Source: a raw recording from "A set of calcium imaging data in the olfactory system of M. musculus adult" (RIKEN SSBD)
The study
The authors use in vivo two-photon GCaMP imaging at several levels of the adult mouse olfactory system, from sensory neurons to mitral/tufted cells, to compare activity during nasal airflow (natural breathing, artificial sniffing or continuous flow) and during odors at several dilutions.

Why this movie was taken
It is one of a series of short scans of the dorsal olfactory bulb in a living, anesthetized mouse, recording ongoing activity with no odor listed. GCaMP3 (brighter when calcium rises) reports mitral/tufted cell dendrites in glomeruli. Both panels show the same 509 x 56 µm strip, 0.66 µm per pixel. Top: fluorescence in gray, fixed contrast, lightly smoothed. Bottom: dF/F against the mean of the whole movie, 5 µm blur: black no change, red +12%, yellow +32%, white +60% or more, blue -10%, cyan -20%. 120 frames, 0.061 s apart, 0.0 to 7.3 s. The airflow condition is not stated and sniff times are unknown. Motion and bleaching are uncorrected, so slow brightness drifts are ambiguous; detector offset is not subtracted. No structures are labeled. The recording was not chosen for its content and may be uneventful.

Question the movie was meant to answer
Without a listed odor, does the calcium signal in the mitral/tufted dendrites change over time, and if so where and with what timing?

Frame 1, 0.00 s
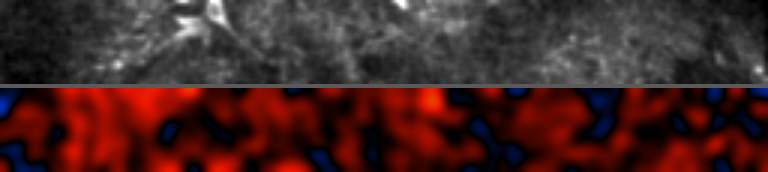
Mitral and tufted cells, the output neurons of the olfactory bulb, send dendritic tufts into glomeruli, where axons of sensory neurons sharing one odorant receptor release glutamate onto them. Periglomerular and short-axon cells shape that input. Airflow alone can drive sensory neurons, partly because many also respond to mechanical force, and anesthetized rodents breathe at 2-4 Hz (PMC7378796). With no odor listed, this scan asks whether dendritic calcium fluctuates on its own or with airflow. GCaMP3 smooths spikes into transients of one to several hundred milliseconds, so it should follow bursts and partly follow breaths at that rate, but not single spikes.

The strip crosses fine-textured GCaMP3-expressing neuropil, probably parts of several glomeruli, separated by dimmer zones that may be glomerular borders, vessels or weakly expressing tissue. One strongly labeled element with a dark center and branching processes is probably a tufted cell body, with its nucleus excluding the sensor, extending dendrites into the neighboring neuropil; its brightness may reflect expression rather than activity.

Calcium signal starts modestly above the movie average across the strip, by about 3% in most neuropil and 6% on one side of that cell, with patches near 10%. This could be the tail of a transient, shared ongoing drive or fluorescence not yet bleached; one frame cannot separate these.

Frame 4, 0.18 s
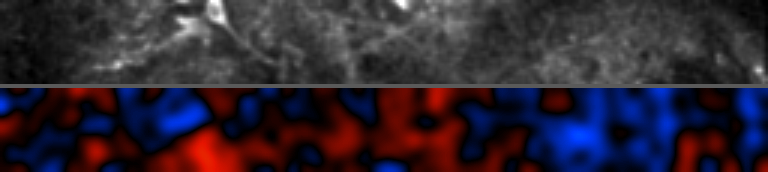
A patch of neuropil between the two diverging processes of the bright cell is probably part of one glomerulus where mitral/tufted tufts were briefly excited. Its GCaMP3 signal peaks at roughly 25-27% above average by 0.06 s, then declines step by step to a peak of about 13% by 0.18 s, halving in a little under 0.2 s. That decay is what GCaMP3 allows after a short burst (in beating heart cells its decay takes about 0.22 s, PMC4630588). The patch is about 55 µm wide and cut off by the strip edge, which fits a glomerulus receiving a short burst of sensory input, perhaps from airflow.

Elsewhere calcium signal falls from its shared high start: the distant neuropil dims first, averaging about 3% below the mean by 0.12-0.18 s, and the neuropil beyond the cell returns to average. Different glomeruli therefore seem to follow different time courses, which argues against uniform bleaching as the sole cause of the bright start.

The bright cell's thick process loses signal beside the rising patch. The tissue shifts sideways by well under a micrometer here, so displacement is a weak explanation for the patch; movement in depth is not measured. A repeat in the same patch would favor real activity.

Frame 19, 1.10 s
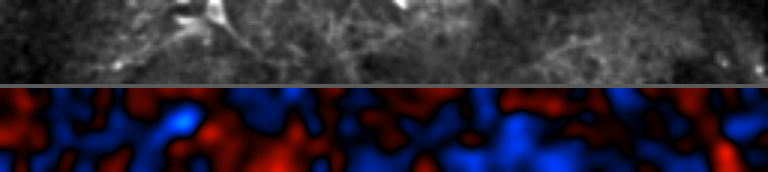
Mitral/tufted dendrites produce weak, local rises in calcium signal in this second, none of them sustained. The patch between the bright cell's processes rises again at 0.55 s, to about 8% on average and 13% at its peak, but the middle neuropil rises with it by about 4%, so the repeat is partly shared and only modestly favors local drive. The distant neuropil brightens weakly at 0.31-0.37 s, drops to about 5% below average at 0.80-0.86 s, and returns to about 3% above at 0.98 s.

Reversals within 0.1-0.2 s do not rule out calcium. In another scan of this series, a sharply bounded glomerulus rises and falls about every 0.36 s and loses more than half of each rise in about 120 ms. Weak breath-timed drive is therefore possible here, although these small changes could also be noise or movement in depth.

One thing persists: part of the bright cell's thick process near the cell body stays roughly 10% below the movie average, with its core lower. Its calcium may be low now and rise later, or the process may lie slightly out of focus. A later rise without a shift in shape would favor calcium.

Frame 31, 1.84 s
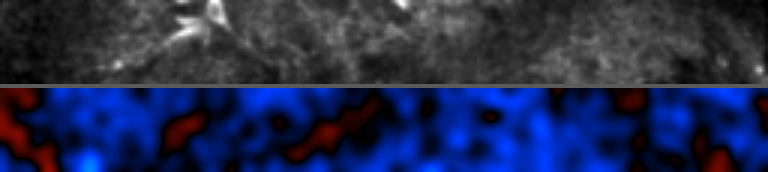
The bright cell's thick process begins a slow recovery, the clearest change in this interval. From 1.10 to 1.84 s its brightness above the surrounding tissue roughly doubles while its width stays the same and its center moves by less than about half a micrometer. The nearby cell body and thin branch do not follow it. A slow, confined rise of this kind favors calcium entry into that dendrite, although movement in depth of an obliquely running process remains possible.

The distant neuropil has its own brief rise: at 1.41 s about 100 µm of it averages 5% above the mean, with patches near 10%, while the middle neuropil and the side beyond the cell are below average. It is back to average or lower by 1.53-1.59 s. That compact territory fits one glomerulus excited on its own, perhaps by airflow.

The side beyond the bright cell drops at 1.47 s and stays low. By 1.84 s nearly all neuropil averages about 3-5% below the mean, so glomeruli may share a gap in drive, such as airflow input between breaths, or the whole tissue may have moved in depth. Bleaching alone would not put fluorescence below the movie mean this early.

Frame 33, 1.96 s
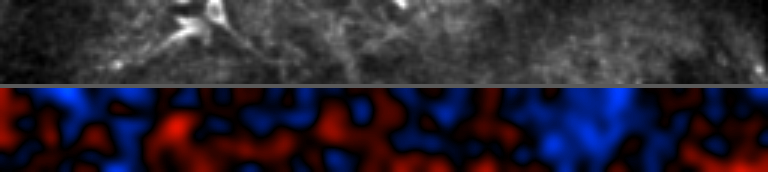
Mitral/tufted dendrites leave the shared low-calcium state, but not all together. Most neuropil is still below average at 1.90 s. By 1.96 s the neuropil around the bright cell is close to average, and the middle neuropil is back at average. The distant neuropil lags: it is at its lowest, about 6% below, at 1.90 s and still about 3% below at 1.96 s. Its glomerulus may therefore receive its drive later in each cycle than the middle neuropil.

GCaMP3 brightens faster than it dims, so a rise within 60-120 ms could reflect renewed excitation, perhaps from airflow. Uneven movement through focus could also produce a lag between regions. A repeat of the same order would favor separately timed drive.

The bright cell's thick process keeps climbing, to about 6% above average with its core near 10%. Because this continues the gradual rise that began before 1.5 s and crosses the shared low, it does not look like the same event as the neuropil's quick recovery.

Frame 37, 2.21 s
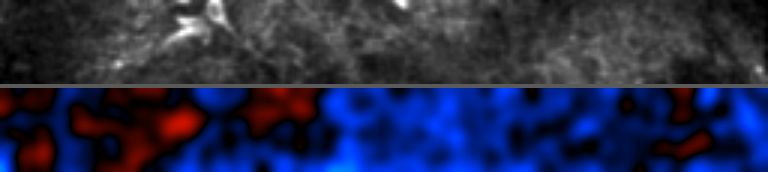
Mitral/tufted dendrites show a brief rise in calcium signal that reaches separate regions at different times. The middle neuropil is back at average by 1.96-2.02 s without rising further. Neuropil beyond the bright cell climbs to about 6% above average at 2.09 s, with patches near 10%, and the distant neuropil peaks with it at about 3%. The middle neuropil is already falling at 2.15 s and reaches about 5% below at 2.21 s, when the distant neuropil is about 3% below and still falling.

The rise reached the distant neuropil but did not keep building. Glomeruli receiving airflow drive at different times could give this staggering. The falls take about 120 ms, near the limit of what GCaMP3 can follow, so they do not by themselves exclude calcium. Movement in depth could still contribute, since the tissue shifts sideways by only a fraction of a micrometer.

The thick process peaks near 10% above average and remains about 5-7% above at 2.15-2.21 s, so it outlasts the neuropil's brief rise. Its slower course suggests calcium in that dendrite is controlled separately from the surrounding tufts.

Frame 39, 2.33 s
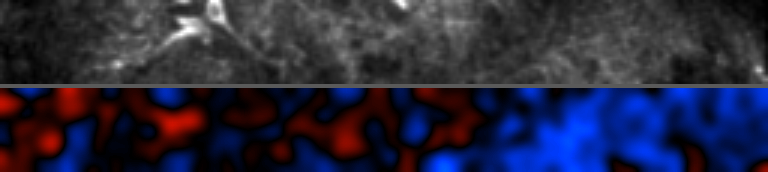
Mitral/tufted dendrites in the middle of the strip return to their average calcium signal while those in the distant neuropil reach a low. The middle climbs from about 5% below average at 2.21 s to average at 2.33 s; the distant neuropil goes from about 3% to 6% below over the same frames. The divide falls near a dimmer zone that may be a glomerular border, and the middle also led at 1.96 s, so the two regions may belong to glomeruli driven at different moments of a cycle. The step is small, and uneven movement through focus could produce the same split, but the tissue does not visibly shift.

The bright cell's thick process is steadier, averaging about 6-7% above the mean with its core near 10%. It holds while the neuropil on both sides goes up and down, which favors sustained calcium in that dendrite, although a lasting small change in depth remains possible.

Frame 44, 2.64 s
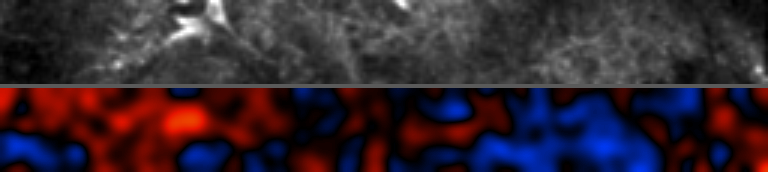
Mitral/tufted dendrites on the two sides of the strip diverge for longer than before. The distant neuropil averages 5-6% below the mean from 2.33 to 2.58 s, with patches near 10%, long enough for GCaMP3 to report low calcium, as expected if its glomerulus receives little drive. Meanwhile, neuropil around the bright cell's thick process and on the side beyond it builds to about 4% above average at 2.64 s. The thick process reaches about 12%, its core higher, with its width unchanged, strengthening the case for calcium entry there.

The patch between the two processes does not join this rise and ends mixed, so it may belong to a separately driven glomerulus. Uneven tissue tilt through focus could also lift one side and lower the other.

The middle neuropil falls after its return at 2.33 s and comes back to average at 2.64 s. Its last three high points, near 1.99, 2.33 and 2.64 s, are about 0.3-0.35 s apart, close to a breathing interval under anesthesia (2-4 Hz, PMC7378796). Three small peaks are only a hint of breath-timed drive.

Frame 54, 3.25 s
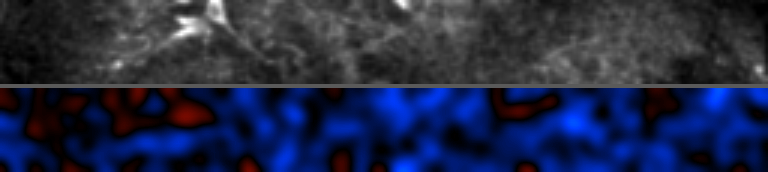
Mitral/tufted dendrites in the distant neuropil brighten twice, first alone at 2.76 s, by about 4%, and then within the first nearly strip-wide rise. Most neuropil is about 2-3% below average at 2.94 s. By 3.07-3.13 s it is above, averaging 7% beyond the bright cell and 6% in the distant neuropil, with patches of 10-15%. At 3.25 s nearly all of it is low again.

The distant highs at 0.98, 1.41, 2.09, 2.76 and 3.13 s are separated by about one or two steps of 0.35 s. That suggests weak drive near 2.9 Hz, within the breathing range under anesthesia, with some cycles much stronger than others. A shared airflow input could therefore lift several glomeruli together. This particular collapse is steeper than most: the distant region loses nearly all of its rise in 120 ms. Some brightness change common to the strip, probably movement in depth, may therefore add to a calcium response.

The side-to-side divergence had reversed by 2.76 s, so it does not show lasting differences in drive. The thick process stays above average through the 2.94 s low, then drops from about 10% to average by 3.25 s along with the strip.

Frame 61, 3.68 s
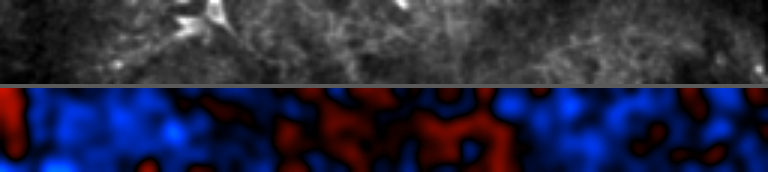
The bright cell's thick process loses its raised calcium signal over about half a second. From about 10% above average at 3.13 s it reaches average by 3.25-3.43 s and about 6% below by 3.68 s. Its width does not change and its center moves by less than about half a micrometer, so sideways displacement cannot explain the loss. Such a gradual decline suits calcium being cleared from that dendrite after its drive ends, although a slow change in depth remains possible. Neuropil beyond the cell also falls, averaging about 6% below the mean at 3.68 s.

The middle neuropil recovers from the shared low and peaks weakly at 3.43 s, about 2% above average, dips at 3.56 s and is raised again by 3.62-3.68 s. The distant neuropil recovers to average at 3.43 s, then falls to about 5% below at 3.56 s and stays low. Both regions thus have a high about 0.3 s after the strip-wide peak, as weak breath-timed input would give, but the distant glomerulus responds less on this cycle. Uneven movement through focus could produce a similar pattern.

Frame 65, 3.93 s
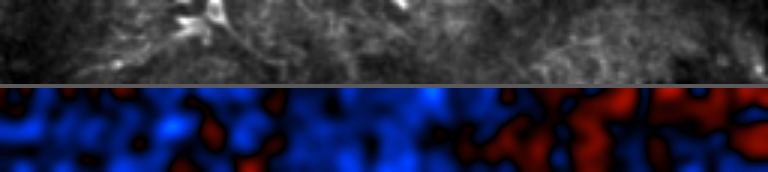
Mitral/tufted dendrites in the distant neuropil show the most glomerulus-like rise in calcium signal so far. From about 4% below average at 3.68 s, this neuropil turns positive at 3.74 s. By 3.80 s a compact region about 100 µm wide averages 6% above, with patches of 10-12% and a fairly sharp edge toward the middle neuropil. That size and boundary fit one glomerulus, perhaps excited by airflow-driven sensory input, and the 120 ms rise is possible for GCaMP3. It keeps about three quarters of the rise at 3.86 s and a quarter at 3.93 s, a fall as fast as that of a sharply bounded, rhythmically active glomerulus in another scan of this series. Calcium can therefore account for it, though movement in depth is not excluded.

The peak comes 0.67 s after the one at 3.13 s, two steps of the suspected 0.35 s rhythm.

The middle neuropil is already falling as the distant region peaks, reaching about 4% below average by 3.93 s. This order fits glomeruli driven at different phases of a breath, but also uneven tissue tilt. The bright cell's thick process stays low, about 7-8% below average, so it does not share the distant rise.

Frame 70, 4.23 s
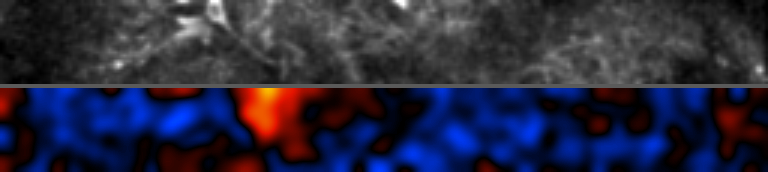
Mitral/tufted dendrites beside the bright cell show the clearest sign yet of a local calcium burst. Neuropil on the outer side of the thin branch stays near average until 4.17 s. By 4.23 s it peaks at about 29% above, strongest where the strip edge cuts it off, well beyond the usual fluctuation. The raised area is about 35 µm wide and follows short branching elements rather than filling a smooth patch. The cell and thin branch barely change in shape and the rest of the strip does not rise, so movement is a weaker explanation here. The pattern fits a few dendritic tuft branches, or part of a glomerulus, receiving an excitatory burst from airflow or intrinsic activity; external tufted cells are known to engage in spontaneous spike bursts (PMC8664379). So steep a rise needs strong calcium entry, and GCaMP3 should hold it over the next few frames.

The distant rise fades to around average, then slightly below. The thick process stays about 7-9% below average. A raised strip beside it at 4.17 s is gone in the next frame, and its center hardly moves, so low calcium explains its dip better than displacement.

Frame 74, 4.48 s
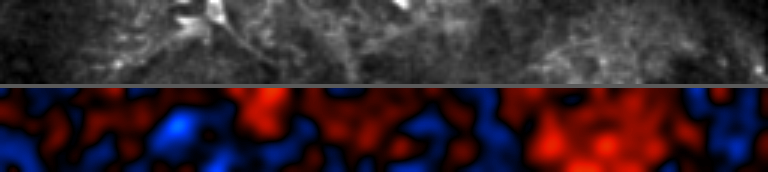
Mitral/tufted dendrites beside the bright cell's thin branch hold their calcium rise as GCaMP3 should. The raised area averages 13% above the mean at 4.23 s, eases to 6% by 4.41 s and is about 7% at 4.48 s, in the same place while the surrounding signal shifts. This makes a real local burst, probably in a few tufts or part of one glomerulus, well supported; whether airflow or intrinsic firing drove it is unknown.

The distant neuropil then rises separately, from an average of 4% below the mean at 4.36 s to about 6% above across roughly 100 µm at 4.48 s, with patches of 10% or more. It is the region that brightened at 3.80 s, so the same glomerulus is probably excited again. Its stronger peaks near 3.13, 3.80 and 4.48 s lie two steps of about 0.35 s apart, with earlier peaks one or two such steps apart and a weak one at 3.43 s between them. The underlying rhythm is therefore nearer 2.9 than 1.5 per second, which fits breathing under anesthesia, with alternate cycles weaker here. Breathing could also move this tissue through focus.

The bright cell's thick process keeps its local dip, so it shares neither rise.

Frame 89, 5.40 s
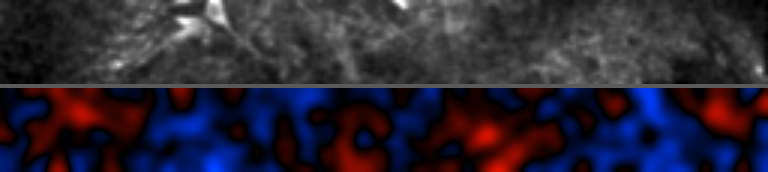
Mitral/tufted dendrites beside the bright cell's thin branch fire more than once. Their calcium signal, easing at 4.48 s, is refreshed at 4.54 s to about 10% averaged over the area, decays to near zero by 4.78-4.84 s, and then returns at 4.97-5.21 s, peaking near 8% at 5.15 s. It is below average by 5.40 s. The returning signal has the same branching pattern as the first burst, so the same tufts are probably excited again. The decay over about a quarter of a second after 4.54 s suits GCaMP3, and repeated firing suits either external tufted cell bursting or repeated sensory input.

The distant neuropil keeps its rise through 4.54 s, fades by 4.66 s, and has smaller highs at 4.84 and 5.15 s. The middle neuropil peaks at 4.72 and 5.09 s, each time ahead of the distant region. Intervals near 0.35 s in both continue the suspected breathing-rate rhythm, with the middle leading by roughly 0.1 s. Because the two regions are offset in time, a single brightness change of the whole tissue does not explain them.

The bright cell's thick process stays low until about 4.9 s, then recovers gradually toward average without a clear change in shape.

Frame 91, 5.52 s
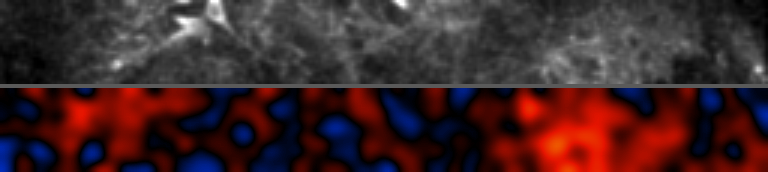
Mitral/tufted dendrites in the distant neuropil show their strongest rise in calcium signal so far. From an average of 2% below the mean at 5.40 s, this region turns positive at 5.46 s, and by 5.52 s roughly 110-130 µm of it averages 7-8% above, with patches of 12-20%. It is the territory that brightened at 3.80 and 4.48 s, so its dendrites probably share one glomerulus, re-excited by airflow input or intrinsic activity. The two-step climb suits GCaMP3, and the middle neuropil stays near average, so the rise is regional.

The peak comes about 0.37 s after the weak distant high at 5.15 s, one more step of the 0.35 s rhythm. Strong peaks therefore do not simply alternate with weak ones; the rhythm holds while the response size varies from cycle to cycle, as weak drive near threshold might produce.

Neuropil beyond the bright cell's thick process also rises, averaging 5% at 5.46 s and 4% at 5.52 s. It leads the distant peak by one frame, so the two could share a drive with different delays, or movement in depth could contribute.

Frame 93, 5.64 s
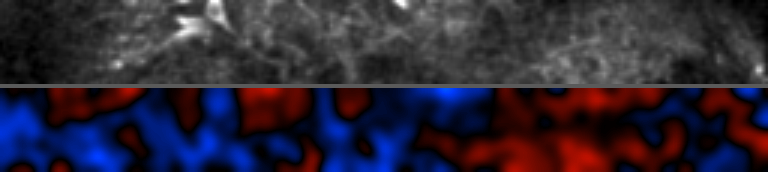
Mitral/tufted dendrites in the distant neuropil lose their calcium rise over several frames, at a pace GCaMP3 can explain. This territory averages 7-8% above the mean at 5.52 s, 5% at 5.58 s and 3% at 5.64 s, so it takes about 100 ms or slightly longer to halve. A sharply bounded glomerulus in another scan of this series decays as fast. The middle neuropil and the side beyond the cell slip only to about 1-2% below average by 5.64 s, so the distant region remains selectively raised. A decaying calcium response in one glomerulus is therefore the simpler reading, although a small shared dip may add to the fall.

Neuropil beyond the bright cell's thick process loses its rise by 5.64 s, so its brightening was briefer than the distant one.

Beside the thin branch, the tufts that burst at 4.23 s brighten again, averaging about 6-7% above the mean at 5.58 s and easing to 4% at 5.64 s. The raised area resembles the earlier branching pattern, so this is probably another, weaker firing of the same tufts rather than noise.

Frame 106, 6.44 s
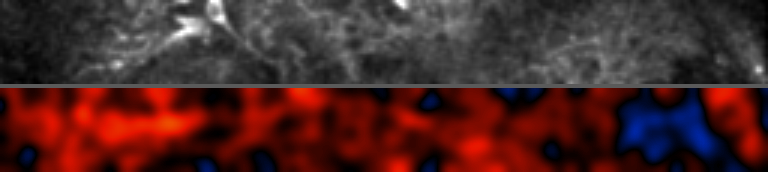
Mitral/tufted dendrites pass through a shared low, then brighten in sequence. Nearly all neuropil averages about 3% below the mean at 5.95-6.01 s. The middle neuropil turns positive first, at 6.07-6.13 s, while the distant region is still at or below average; by 6.19 s the middle averages 3% above and the distant region 5%. The distant rise holds at 3-4% through 6.32 s as the middle slips back below average. This is the order expected if the two regions are glomeruli driven at different phases of each breath, the middle leading by roughly 80-90 ms, a quarter of a 0.35 s cycle.

At 6.44 s the bright cell's side jumps from about average to 8% above in one frame, with the middle reaching about 5%, while the outer distant neuropil stays slightly low. So broad and abrupt a rise could be strong shared drive or movement in depth; only a slow decay there would favor calcium.

The bright cell's thick process has been climbing since about 5 s, crosses its average near 5.7 s and reaches about 12% at 6.44 s. Most of that climb is gradual and confined to the process, which favors calcium building up in that dendrite, with the last step shared with its surroundings.

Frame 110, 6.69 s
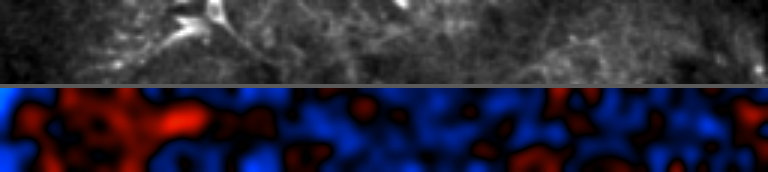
Mitral/tufted dendrites beyond the bright cell's thick process lose calcium signal gradually, which partly meets the slow-decay test I set. Their neuropil averages 8% above the mean at 6.44 s, 7% at 6.50 s, 5% at 6.56 s and still about 2-3% at 6.63-6.69 s. Halving over roughly 150 ms suits GCaMP3 after a modest excitation, perhaps by airflow, so the abrupt 6.44 s rise probably includes real calcium entry. The middle neuropil falls faster, from about 3% above at 6.56 s to 1% below at 6.63 s and 2% below at 6.69 s, and the inner distant neuropil falls with it. Both had peaked near 6.50-6.56 s, about 0.35 s after their previous high, so this is the falling phase of another breath-rate cycle, perhaps with some shared brightness change.

The thick process near the cell body holds about 8-10% above average, its core nearer 15%, with no change in width and little movement of its center. Tissue between the cell's two processes dips only about 3%, within its usual fluctuation, so it gives little support for displacement. Calcium in that dendrite therefore probably remains raised while its surroundings decay.

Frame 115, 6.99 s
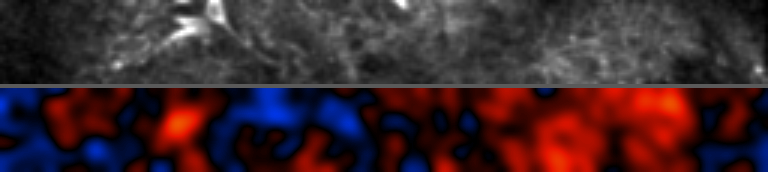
Mitral/tufted dendrites in the distant neuropil build a strong calcium rise, probably as one glomerulus is excited again. This is the territory that brightened at 3.80, 4.48 and 5.52 s. From an average of about 2% below the mean at 6.75 s, it is at average at 6.81 s, 4% above at 6.87 s, 6% at 6.93 s and 7% across roughly 140 µm by 6.99 s, with patches above 12%. A climb sustained over about 0.25 s suits GCaMP3, and its outer edge follows the dim zone, a possible glomerular border.

The middle neuropil rises first, reaching 2-3% above average at 6.81-6.87 s, then fades as the distant region strengthens. This repeats the order seen near 6.1-6.2 s: two neighboring regions rise at the same breathing-like rate, the middle leading by about a quarter of a cycle. Airflow drive reaching different glomeruli at different phases explains this more simply than noise, though tissue tilting through focus with each breath could imitate it.

The bright cell's thick process holds about 12% above average, its core higher, while the neuropil around it is near average. Its center moves little and its width is unchanged, so sustained calcium is favored.

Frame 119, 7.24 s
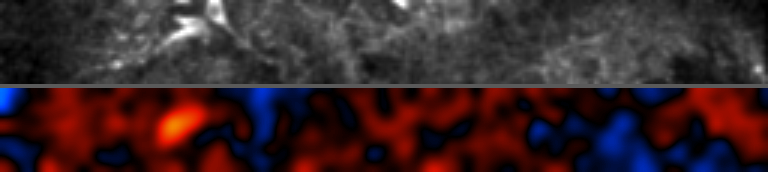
Mitral/tufted dendrites in the distant neuropil lose their calcium rise quickly. Their average falls from 7% above the mean at 6.99 s to about 3% at 7.05 s and near zero by 7.12-7.24 s. A drop of about 60% in one frame is faster than GCaMP3 usually allows. Most of the strip dips slightly in the same frame, so a shared brightness change, probably movement in depth, contributes to the fall. It does not cancel the response, because the preceding climb lasted four frames, stayed within one territory and matched the timing of the earlier rises. The middle neuropil dips at 7.05 s, then rises to about 3% by 7.18 s, about 0.3 s after its last high, continuing the breathing-rate rhythm.

The bright cell's thick process behaves differently: it stays at 11-12% through the 7.05 s dip and reaches about 15% by 7.24 s, its core above 20%, with its width unchanged and little movement of its center. Persistence since 6.44 s suits sustained calcium entry in this dendrite of a probable tufted cell. The cell body does not brighten with it, so the calcium appears local, although a slow change in depth is not excluded.

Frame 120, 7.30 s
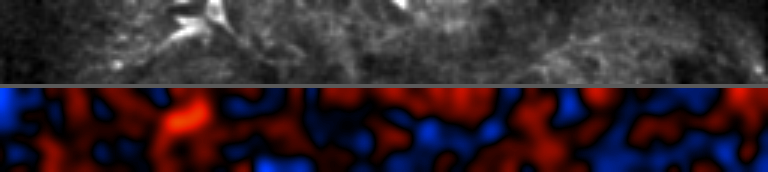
Mitral/tufted dendrites show no new calcium response as the recording ends. Middle neuropil, about 3% raised at 7.24 s, is near average by 7.30 s, the falling side of another small cycle, and the distant neuropil stays near average. The bright cell's thick process eases from about 15% to 11% above average, still well raised.

Without a listed odor, three kinds of activity are therefore supported. Tufts beside the thin branch burst at 4.23 s and brighten again at 4.54, near 5.15 and at 5.58 s. The middle and distant neuropil rise and fall at about 2.9 per second through the recording, the middle leading by about 80-90 ms, with the change of timing falling on the dim zone between them. That rate lies in the breathing range under anesthesia, so airflow is the likely pacemaker, though no breathing record confirms it and movement in depth may add to it. The thick process swings slowly over seconds without changing width, probably reporting local calcium in that dendrite.

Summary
Mitral and tufted cells receive glutamate in glomeruli from sensory neurons sharing one odorant receptor, and local interneurons shape that input. Airflow can also drive these sensory neurons without odor, and some tufted cells fire bursts on their own. GCaMP3 reports the resulting dendritic calcium, rising faster than it falls.

Over 7.3 s the dendrites showed weak but structured activity. Middle and distant neuropil rose and fell at about 2.9 per second throughout, each cycle averaging only a few percent; the stronger distant peaks, near 1.41, 3.13, 3.80, 4.48, 5.52, 6.19 and 6.99 s, averaged 5-8% over about 100-140 µm. Middle neuropil led distant neuropil by about 80-90 ms. A patch between the bright cell's processes flashed at 0.06 s and faded over about 0.2 s, with a weaker, partly shared repeat at 0.55 s. At 4.23 s tufts beside the thin branch rose to nearly 30%, and the same area brightened again at 4.54, near 5.15 and at 5.58 s. The bright cell, probably a tufted cell, has a thick process that changed slowly: low until about 1.3 s, high at 2.0-3.1 s, low at 3.8-5 s and high again from 6.4 s. Movement in depth may contribute, especially to strip-wide changes; sideways movement stayed below about half a micrometer.

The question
Yes, the calcium signal changes without a listed odor, in at least three ways. Middle and distant neuropil carry a rhythm near 2.9 Hz, within the 2-4 Hz breathing range of anesthetized rodents (PMC7378796). Its timing steps by about a quarter of a cycle at the dim zone between them, as expected of neighboring glomeruli driven at different breath phases. A rhythm of 2.8-2.9 Hz also appears in two other scans of this series, in one of them strongest within a single sharply bounded territory, which movement would not readily produce. Breath-locked activity is therefore likely, but no breathing record confirms it. Tufts beside the thin branch burst at 4.23 s, with weaker returns for more than a second. The thick process changes over seconds. The shared lows at 1.84 and 6.01 s and the abrupt strip-wide rise and fall at 3.07-3.25 s remain ambiguous between common drive and movement.

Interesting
1. Two adjoining regions follow the same rhythm with different timing, and the size of each response varies greatly from cycle to cycle. Weak airflow drive reaching each glomerulus at its own phase would explain this. Confidence is moderate to good for the rhythm and moderate for calcium as its cause. A respiration trace, a calcium-insensitive second fluorophore and occluding the naris would test it.

2. The burst at 4.23 s occupied about 35 µm, followed a branching pattern and recurred in the same place at irregular intervals, while the neighboring neuropil did not share its onset. It may be a few tuft branches of one cell, driven by intrinsic external tufted cell firing or by sensory input. Confidence is good that it is calcium, low on its source. Blocking glutamate receptors while imaging the whole glomerulus could separate these.

3. The thick process roughly doubled its brightness above the surrounding tissue twice, with constant width and little movement, while the cell body and thin branch did not follow. This suggests calcium confined to that dendrite, with a slow change in depth as the main rival. Confidence is moderate. Fast volumetric imaging, or recording the cell's spikes, would decide.

